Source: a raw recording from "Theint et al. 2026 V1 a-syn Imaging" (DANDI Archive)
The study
Thy1-jRGECO1a mice received alpha-synuclein pre-formed fibrils, which seed aggregates, or a control solution in primary visual cortex (V1). They were imaged awake through a cranial window over the following months, to ask how cortical alpha-synuclein pathology affects spontaneous and visually evoked neuronal activity.

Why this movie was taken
It is one of many recordings, not chosen for its content, and may be uneventful. Awake, head-fixed mouse 758 faces a black screen 5 months after injection; fibril or control is not stated. Upper layers of V1, single plane, depth not given. jRGECO1a, a red calcium indicator, brightens in neurons and their processes when they fire; it does not report aggregates. Left: fluorescence. Right: same field, rise above each pixel's 30th percentile in this clip, 0% (black) to +64% (white); faint flickering grain is photon noise. Pixels 1.1 µm. The 59.6 s clip has 150 frames, each averaging 4 raw frames taken at 10 Hz (0.4 s per frame), from raw frames 2347-2946 of 3000. Frames are smoothed and rigidly aligned; motion in depth remains and bleaching is uncorrected. Averaging blurs fast events. No stimulus events are listed.

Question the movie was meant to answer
What spontaneous calcium activity, if any, occurs in this field, where and when, and is it shared between cells?

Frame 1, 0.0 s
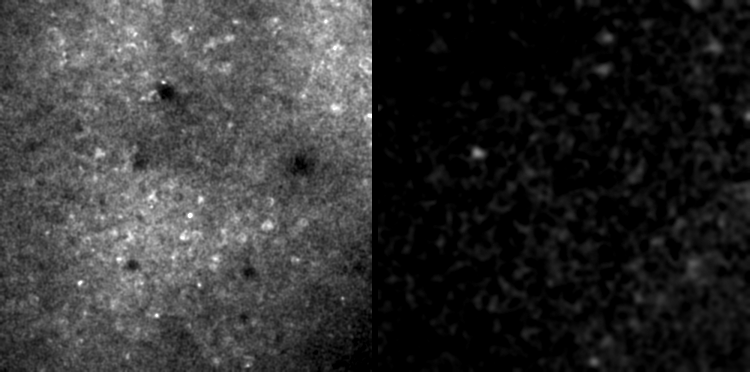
Excitatory neurons in the upper layers of V1 sit here in a dense neuropil of dendrites and axons. The Thy1 promoter drives jRGECO1a mainly in pyramidal cells. When such a neuron spikes, voltage-gated channels admit calcium, which binds the indicator and brightens it; pumps and buffers then clear the calcium over hundreds of milliseconds, so each 0.4 s frame reports recent firing rather than single spikes. With the screen black, activity should come mainly from recurrent cortical circuits, thalamic input and arousal or movement. The recording asks which cells fire on their own, and whether they fire together. Alpha-synuclein pathology could alter either, but aggregates are invisible here and the treatment is unknown.

The network is mostly quiet now. One soma-sized source left of centre stands clearly above its own baseline and matches a bright spot in the fluorescence, so it is probably a neuron that has just fired. A few weaker spots, toward the top and at the right edge, may be other active cells or processes. The faint, broad rise at lower right could be neuropil activity, but depth motion, bleaching or noise in dim tissue could also produce it. Unlabelled dark holes are probably blood vessels in cross-section, and the small steady puncta may be processes or autofluorescent granules.

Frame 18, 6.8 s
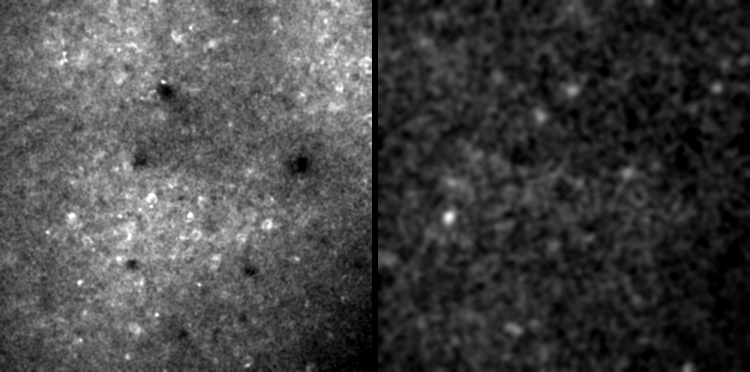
Different neurons fire in turn over these seconds, with little sign of the whole network firing together. The cell active at the start is at baseline by 0.4 s, weakly raised from 0.8 s and stronger again at 1.6 s, so it probably fires more than once. One of the weak sources near the top peaks at 1.2 s, so it was probably a real cell. A soma at the upper right edge brightens to about 45% above baseline at 3.2 s, drops at 3.6 s and is strong again at 4.0 and 4.4 s. Two bursts fit this better than one slow decay. A soma beside the upper vessel then fires briefly at 4.8 s, and two cells right of centre follow weakly at 5.6 s.

Now a neuron on the left, weakly raised at 6.4 s, is the most active at about 55%, with weaker sources and a diffuse rise across the field, larger on the left. Vessels, rings and puncta keep their pattern, so shared activity in dendrites and axons is a better explanation for the rise than a large shift in depth. Whether the cells themselves are synchronous remains unproven.

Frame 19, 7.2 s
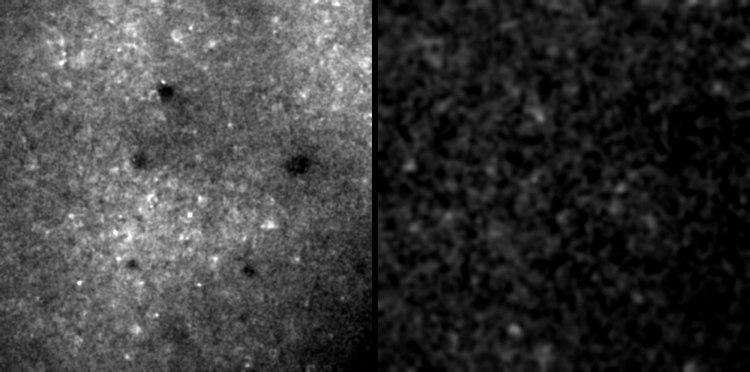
The surge at 6.8 s fades within one frame, as expected if a short bout of firing has ended and calcium is being cleared. The active neuron on the left falls from about 55% to 21% above baseline, and relative to its surroundings keeps roughly a third of its signal. In Thy1-jRGECO1a mice the indicator's signal halves in about 0.11 to 0.18 s after a visual response [PMC6181368], so a loss of this size in 0.4 s needs no extra cause. The vessels, ring-shaped somata and steady puncta keep essentially the same pattern, which argues against a large shift in depth.

The diffuse rise falls by roughly half across the field at the same time. Shared input to dendrites and axons that stops together would do this. A small source at lower left of centre stays raised, as does another near the upper vessel, so the drop is not uniform and individual cells are partly independent of the diffuse signal.

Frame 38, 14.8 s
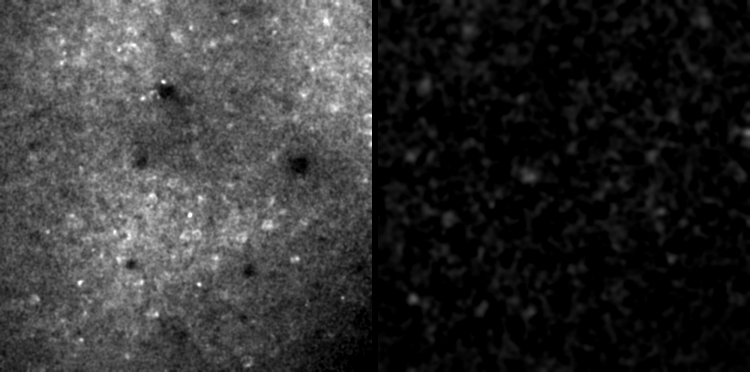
Activity goes from one lone neuron to a brief group. At 8.4 s a central soma is the only strong source, about 61% above baseline, and it brightens in the fluorescence too. It is at 21% by 8.8 s and near baseline by 9.2 s, as expected of a burst of spikes followed by rapid calcium clearance. A soma near the top right fires more modestly at 10.0 s. The field then stays quiet except for slight swings in the diffuse signal and a lower-left soma weakly raised at 12.4 s.

At 14.0 s the diffuse signal rises to about 9%, more on the left. One frame later it has dropped, but several separate neurons stand out: one at the right edge and one left of the large right-hand vessel (both over 50%), one below the small left vessel (44%), and weaker ones at lower left. All are weak by 14.8 s. Their rise as the diffuse signal falls is hard to explain by focus, and the outlines of cells and vessels stay the same. A wave of shared input followed by firing in a few cells would fit, but a single sequence does not show cause.

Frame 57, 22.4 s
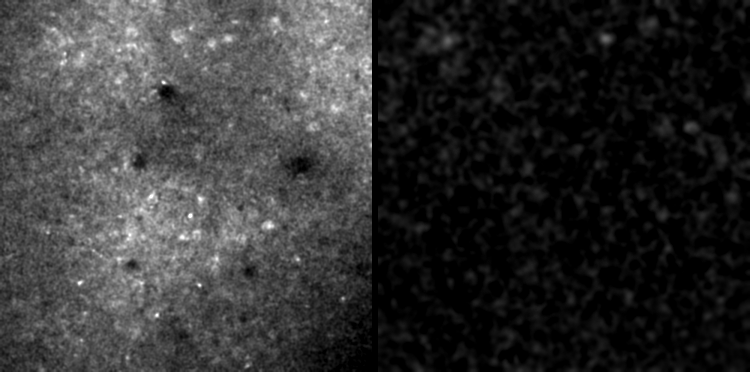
Activity passes between individual neurons, with short lulls, rather than forming one network event. A cell at the right edge flickers until 16.4 s, when a soma below and right of centre fires (51%) with weaker companions. Another, above the large right-hand vessel, fires alone at 17.6 s (48%). By 18.4 s only one weak source at upper left remains.

At 20.0 s the ring-shaped soma beside the upper vessel brightens strongly. It reaches the top of the scale at 20.4 s, is still at 48% at 20.8 s and falls to 12% by 21.2 s. Because calcium signals in these mice decay within a few tenths of a second, three bright frames imply repeated spikes. A different soma near the top, at the site raised at 1.2 s, takes over at 21.2 s and peaks at 21.6 s with a central cell. It is still weakly raised at 22.4 s.

A source near the bottom edge accompanies the 20.4 s peak, and one at lower right strengthens slowly. This loose clustering could reflect shared recurrent or arousal input, but chance overlap is possible. The diffuse signal shifts from the lower half at 16.0 s to the upper left at 17.2 s, consistent with changing neuropil input.

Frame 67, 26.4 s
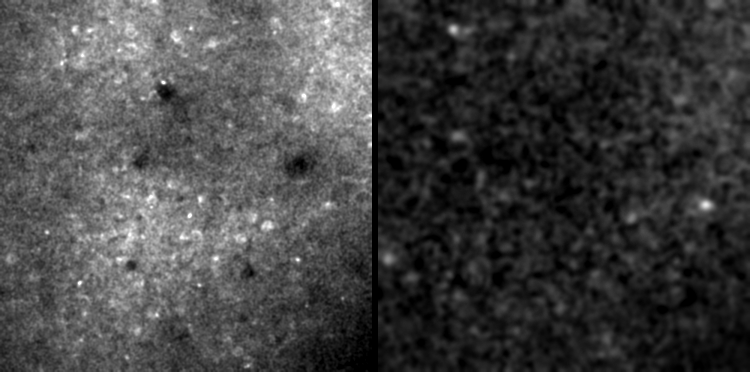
Several scattered neurons become active in a staggered group at the end of this interval, after about 3 s with only weak firing. A cell left of centre and one at the left edge rise first, at 26.0 s, with weaker sources at upper left. The strongest, below the large right-hand vessel, is barely raised at 26.0 s and stands at about 49% by 26.4 s, bright in the fluorescence too, as expected of a fresh burst of spikes. By then the cell left of centre is already fading, while an upper-left soma peaks. A looser group, mostly at upper right, appears at 24.4 s and is gone by 25.2 s.

Both groups coincide with diffuse rises, and nearly every source vanishes at 23.2 and 25.2 s. Vessel and cell outlines keep their pattern through these swings, so shared recurrent or arousal input to cells and neuropil is a better explanation than a large shift in depth. The strong right-hand neuron is convincing; the differing onsets mean that the others share at most a loose window of activity.

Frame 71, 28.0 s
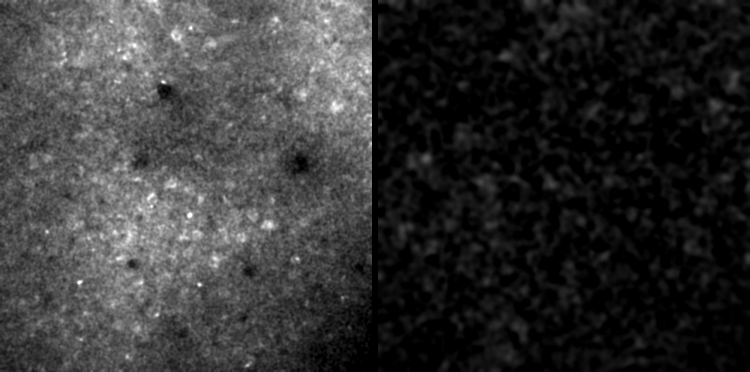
The scattered firing at 26.4 s continues as a staggered relay of individual neurons, then stops almost completely by 28.0 s. The left-edge soma, weaker at first, peaks at 26.8 s alongside a cell left of the large right-hand vessel. By 27.2 s both have faded, while a soma at mid-left reaches about 62% and a small source just below that vessel and one at lower left are bright. The left-edge cell's build-up supports it as real, and its different peak time weakens the case for one synchronous event.

The strong right-hand neuron falls to 21% at 26.8 s and near its surroundings at 27.2 s, then returns to 35% at 27.6 s with a neighbour: probably calcium clearance followed by a second burst. The mid-left soma remains weakly raised to 28.0 s, plausibly residual calcium or a few further spikes.

The final quiet includes the diffuse signal, while the steady puncta and outlines hardly change. The cells and the surrounding neuropil therefore probably quieten together.

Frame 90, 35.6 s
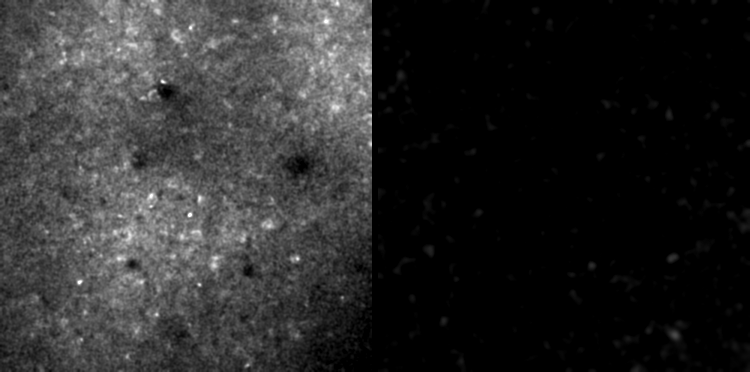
Sparse firing resumes around 30 s as a short sequence of separate neurons, then the field returns towards silence. A lower-left soma fires first, reaching about 47% at 30.0 s and holding it at 30.4 s. A soma above and to the left of the upper vessel joins at 30.4 s (51%), with weaker sources near the centre and toward the left. One frame later a lower-right soma takes over (50% at 30.8 s) as the first two fade. All brighten in the fluorescence, as expected if bursts of spikes let calcium in, and all are back near baseline by 32.0 s, as rapid clearance predicts.

Their overlap could reflect shared recurrent or arousal input, since the diffuse signal rises with them. The staggered onsets argue against tight synchrony.

Afterwards only weaker sources appear, including one right of lower centre at 32.0 s and more clearly at 34.8 s, and others at lower right. The soma beside the upper vessel also fires briefly at 35.2 s. By 35.6 s almost nothing is raised.

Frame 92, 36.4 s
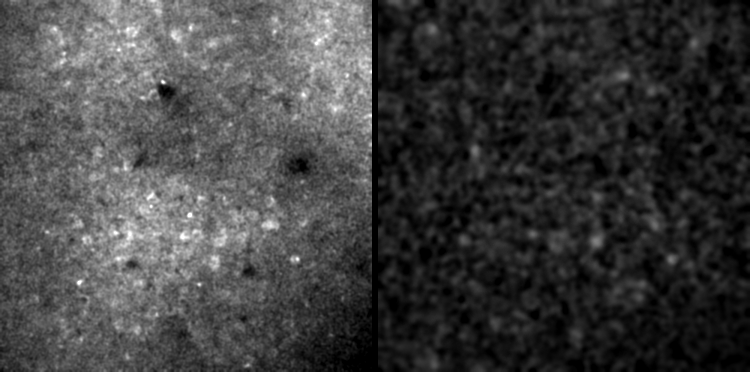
Activity in the neuropil probably rises across nearly the whole field within 0.8 s, while no neuron fires strongly. At 36.0 s the diffuse signal is raised mostly in the lower half (about 4%, against 1.5% above); by 36.4 s it is about 7% everywhere. A wave of synaptic input to dendrites and axons, perhaps with arousal, could do this. In mouse V1, stimulus-independent neuropil fluctuations are coherent over at least 200 µm [PMC5519560].

A shift in depth is a weaker explanation. The small vessel left of centre does look like a slit for one frame, but the rest of the vessels, rings and steady puncta keep their pattern. A slight movement cannot be excluded.

Weak soma-sized sources stand slightly above the diffuse signal at upper left, left of that small vessel and just below centre, and may be firing modestly. A lower-right source fades and returns between 36.0 and 36.4 s. None is strong, so this looks like shared subthreshold or sparse input rather than many cells bursting together.

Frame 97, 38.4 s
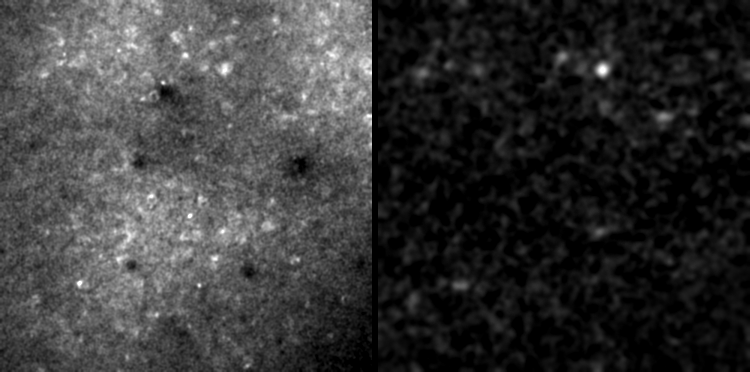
A neuron near the top, to the right of the upper vessel, fires strongly at the end of this interval, following a small neighbour by about one frame. The neighbour brightens first, at 37.6 s, when the main cell is only faintly raised. By 38.0 s the main cell is by far the strongest source and bright in the fluorescence too, and it stays strong at 38.4 s. Since calcium signals in these mice decay within a few tenths of a second, holding that level probably takes repeated spikes. The lead could reflect local recurrent input, but one such pairing cannot show a connection.

A right-edge soma brightens at 37.6 and 38.0 s, and a lower-left source is weakly raised at 38.0 and 38.4 s, so activity overlaps loosely across a few cells while most stay quiet. The field-wide rise of 36.4 s is mostly gone by 37.2 s. The strong firing therefore comes after that wave, not at its peak.

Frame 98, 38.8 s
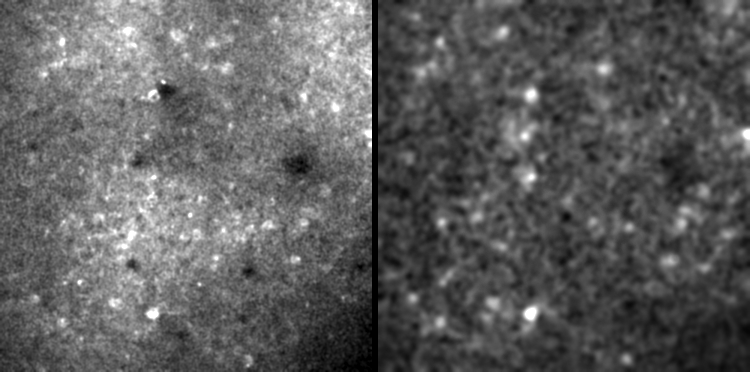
Many scattered neurons and the surrounding neuropil brighten within one frame, the broadest co-activation so far. The diffuse signal jumps from about 4% to 18% above baseline. The strongest cell is a soma at lower left of centre, absent at 38.4 s and now at the top of the scale and filled in the fluorescence; the same site was raised at 14.4 s, so it is probably a real neuron firing a fresh burst. A right-edge soma and the ring-shaped soma beside the upper vessel, active earlier at 20.4 s, also stand out, as do two sources below that vessel and weaker ones across the field. The neuron that led at 38.0 and 38.4 s is fading relative to its brighter surroundings, consistent with calcium clearance.

Shared recurrent or arousal input could recruit such a group together with its neuropil. The steady puncta are about a tenth dimmer, but they already were at 38.4 s, before the jump, and most outlines keep their pattern. A slight movement is therefore possible but would not easily produce filled, bright somata. It could still exaggerate the weaker sources, so how many cells truly join remains uncertain.

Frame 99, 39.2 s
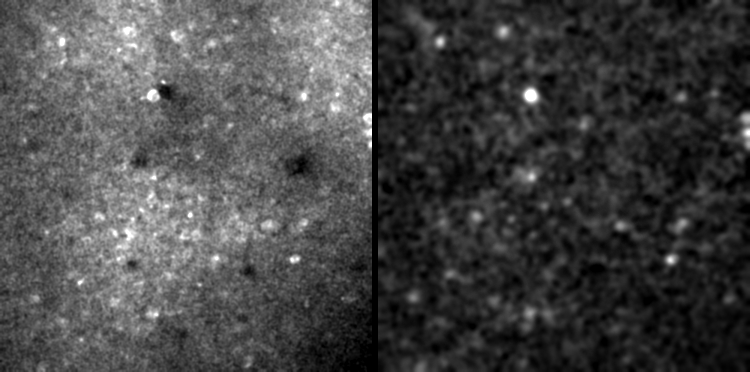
The broad co-activation subsides within one frame, leaving a handful of neurons active. The soma beside the upper vessel stays at the top of the scale while the diffuse signal halves, and in the fluorescence its ring now looks filled and bright. Brightness held against falling surroundings fits continued spiking, and repeats its activity at 20.4 s. At the right edge, one source becomes a cluster of two or three, perhaps neighbouring cells or parts of one cell cut by the edge. A lower-right source also strengthens, and two at upper left persist, as does one below the small left vessel.

The soma at lower left of centre falls from the top of the scale to about 34%, still well above its surroundings at 10%. With a signal that halves in under 0.2 s in these mice [PMC6181368], this is what calcium clearance after a burst should look like. The weaker sources and the diffuse signal fade together, as expected if shared input was brief. Depth motion is not needed for either loss, though a slight shift cannot be ruled out.

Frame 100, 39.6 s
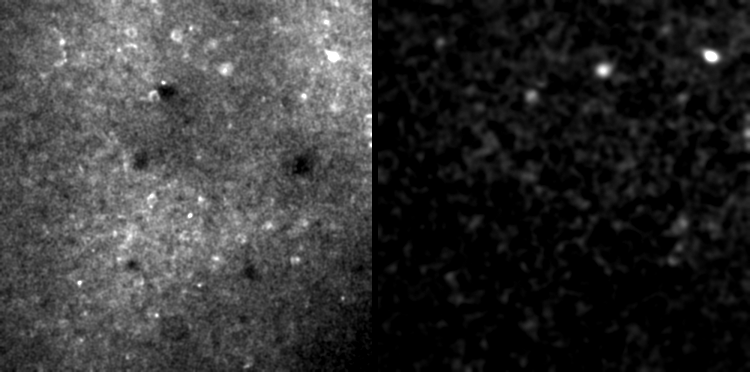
Activity passes to two neurons in the upper right half while most of the field falls quiet. The soma right of the upper vessel, the one that led at 38.0 and 38.4 s and had fallen to 18% at 39.2 s, is back at 57%: a renewed burst. A brighter, tapered neuron nearer the upper right corner rises from its surroundings to the top of the scale within the frame. Both stand out in the fluorescence while the diffuse signal falls, so fresh spikes are likely. Sharing a frame could reflect common input, but one coincidence cannot show it.

The soma beside the upper vessel drops by at least half, to about 32%, and its outline remains visible as a dim ring. Calcium clearance after its burst explains a fall of this size. The right-edge cluster and lower-right sources fade too. The steady puncta and vessel outlines are close to their usual pattern, so the return to sparse activity is probably neuronal rather than a change of focus.

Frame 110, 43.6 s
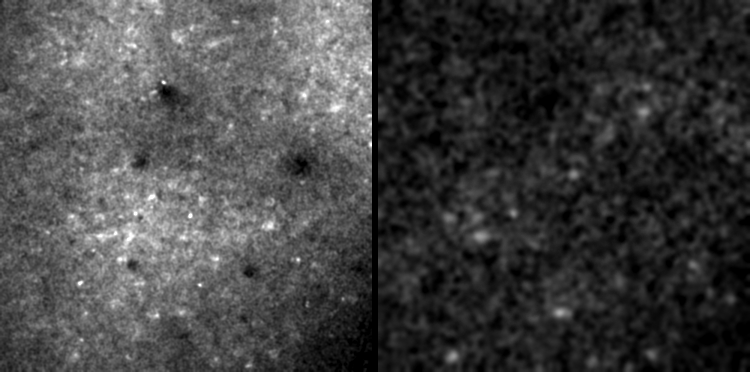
Two neurons fire repeatedly and largely in alternation while most of the field stays quiet. At 40.0 s the tapered neuron near the upper right corner is still at the top of the scale, and the soma right of the upper vessel at 45%. As both fade, the soma beside the upper vessel climbs to 54% at 40.4 s with the diffuse signal near zero. The tapered cell then returns at 41.2 and 41.6 s, and the vessel-side cell fires a further strong burst at 42.0 s, reaching the top of the scale when the tapered cell is back at baseline. It falls to 18% by 42.4 s, as calcium clearance predicts. A cell below centre is active at 41.2 and 42.0 s, and a left-hand soma flashes at 43.2 s. The opposed peaks give no sign of tight synchrony; chance could also produce them.

From 42.8 s a diffuse rise spreads from the lower half to the whole field (7 to 9% by 43.6 s), as at 36.0 to 36.4 s, with only weak local sources. Shared neuropil input is the likelier cause. Streak-like processes also emerge, which could be active dendrites or axons, or a slight shift in depth.

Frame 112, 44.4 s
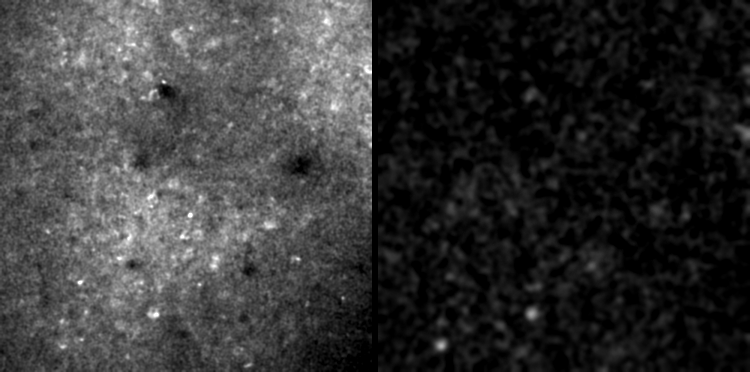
The network falls nearly silent, and two separate neurons at lower left then become the clearest compact sources. The field-wide rise of 43.6 s subsides over two frames, with most of its weak sources; a small source left of centre and faint activity toward the upper right edge remain at 44.0 s. By 44.4 s the two lower-left cells reach about 35% above baseline. Both sites have been active before, one at 30.0 to 30.4 s and the other at 38.8 s, so these are probably the same neurons firing again rather than new structures entering focus. They rise as the diffuse signal falls, and sharing a frame is only weak evidence for common input.

The streak-like processes fade with the diffuse signal, and the soma beside the upper vessel shows its curved outline with only a faint rise. Either a short bout of neuropil activity has ended or the plane has moved slightly; the overall pattern of vessels and puncta is little changed, which favours the first.

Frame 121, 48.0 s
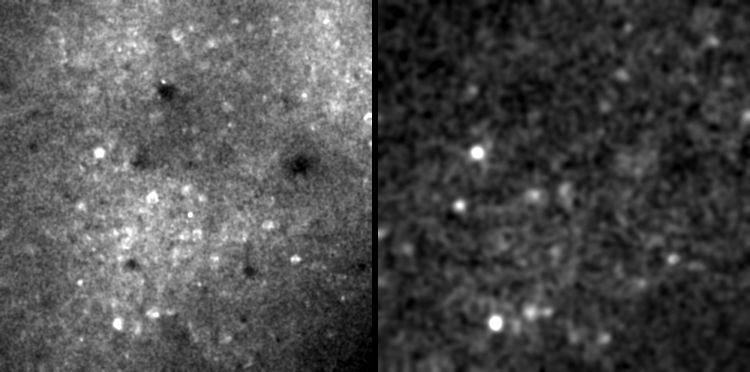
Activity stays sparse for about 3 s, then many scattered neurons brighten together over two frames. The two lower-left sources fade almost to baseline by 44.8 s. The soma right of the upper vessel, which also fired at 38.0 and 39.6 s, is active at 45.2 and 45.6 s and fades by 46.4 s; a right-edge cell follows weakly at 46.0 s.

At 47.6 s three cells begin to rise: one at lower left (33%), the upper lower-left cell from 44.4 s (24%) and one left of the small left vessel (20%). At 48.0 s the first and last reach the top of the scale and appear as filled, bright discs, with the third at 50%. A smaller soma at left (55%), a central pair and a right-edge cell join. The left soma occupies the site active at 0.0 s, so it is probably a recurring neuron. The build-up before the peak fits firing better than a sudden change of focus.

The diffuse signal rises from about 4% to 12% with them, so shared recurrent or arousal input may recruit cells and neuropil together. The outline beside the upper vessel fades and the puncta dim slightly, so a small shift may still inflate the weakest cells.

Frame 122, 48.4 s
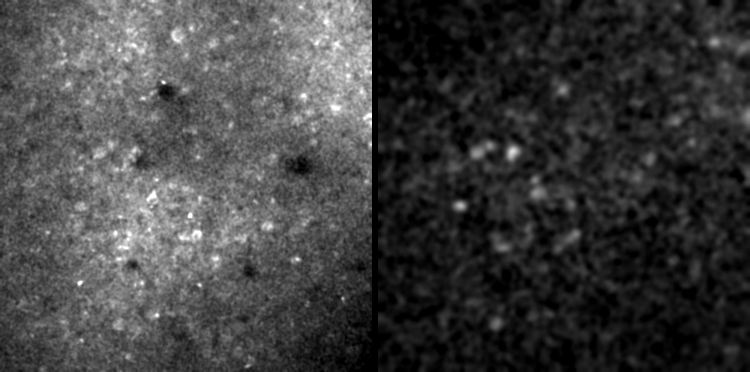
The co-activation at 48.0 s breaks up within one frame as calcium is cleared from most of the cells. The soma left of the small left vessel falls from the top of the scale to 34%, with a fainter companion beside it, and the lower-left soma from a filled, bright disc to a dim ring at 24%. With a signal that halves in under 0.2 s in Thy1-jRGECO1a mice [PMC6181368], losses of this size in 0.4 s fit the end of a burst. The diffuse signal also falls, from about 12% to 7%.

The fall is not uniform. The small soma at left (38%) and the right-edge cell remain raised, plausibly from residual calcium or further spikes. A new source beside the small left vessel is now the strongest (48%), with a weaker one right of the upper vessel. They brighten as the diffuse signal falls, so fresh firing is likely, although a cell newly in focus would look similar. The group at 48.0 s was therefore brief, and its members do not decay or renew their firing in step.

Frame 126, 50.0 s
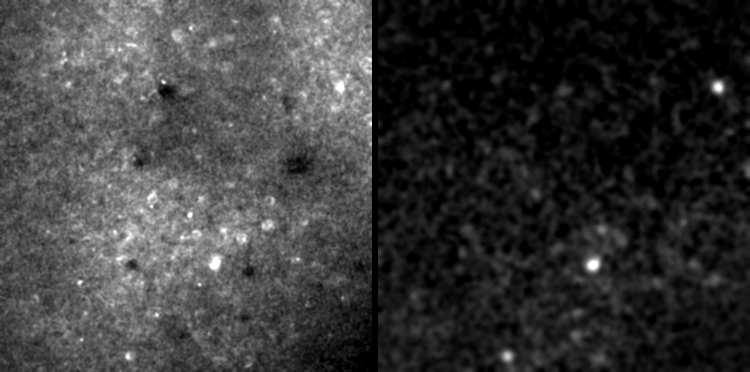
After about a second of weak activity, three well-separated neurons fire in a staggered sequence. A soma near the upper right edge brightens first, at 49.6 s, and rises further at 50.0 s. Then a lower-centre soma becomes the strongest source within one frame, near the top of the scale, and a weaker one appears near the bottom edge. All three are bright in the fluorescence while the diffuse signal stays low, so bursts of spikes are likely. The two-frame build-up makes the upper-right cell the most secure, and the bottom-edge site also flashed at 20.4 s. The offset onsets give no evidence of tight synchrony, though loose shared input remains possible.

The source beside the small left vessel drops from 48% to 20% by 48.8 s and then disappears, as one brief burst would. A patch farther left of that vessel fluctuates until 49.6 s. It lies about 15 µm from the soma that was brightest at 48.0 s, so it is probably a neighbouring cell or process with its own activity, rather than lingering calcium in that soma.

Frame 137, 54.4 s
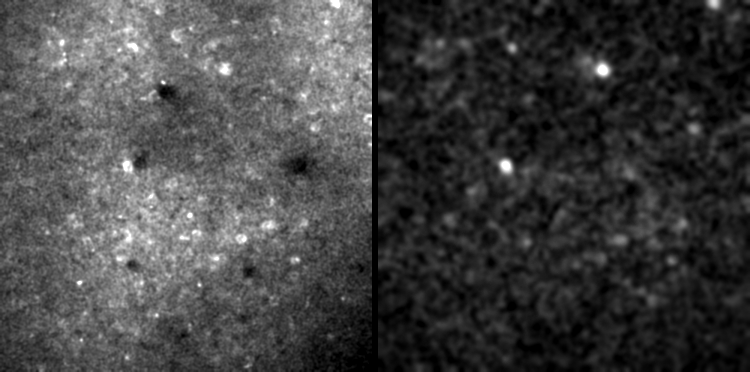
Individual neurons fire in a relay, pause at 52.4 s, then several fire in overlapping bursts. The lower-centre soma stays near the top of the scale at 50.4 s, joined by a cell right of centre (48%). A right-edge soma follows at 50.8 s (50%) and one at the bottom edge at 51.2 and 51.6 s.

After the lull, the soma right of the upper vessel stays strongly raised in every frame from 52.8 to 54.4 s. Its signal would fall within a few tenths of a second without new spikes, so it is probably firing throughout. The soma beside the upper vessel joins at 53.2 and 53.6 s. A cell above the large right-hand vessel builds from 24% to 63% between 52.8 and 54.0 s, and one at the right edge peaks at 53.6 s.

By 54.4 s the vessel-side cell is near its surroundings and the right-hand one weak, consistent with calcium clearance. A soma beside the small left vessel, raised at 54.0 s, now reaches the top of the scale; it lies about 17 µm from the source seen there at 48.4 s, so it is probably a different cell. The overlap could reflect shared recurrent or arousal input, but durations and peaks differ.

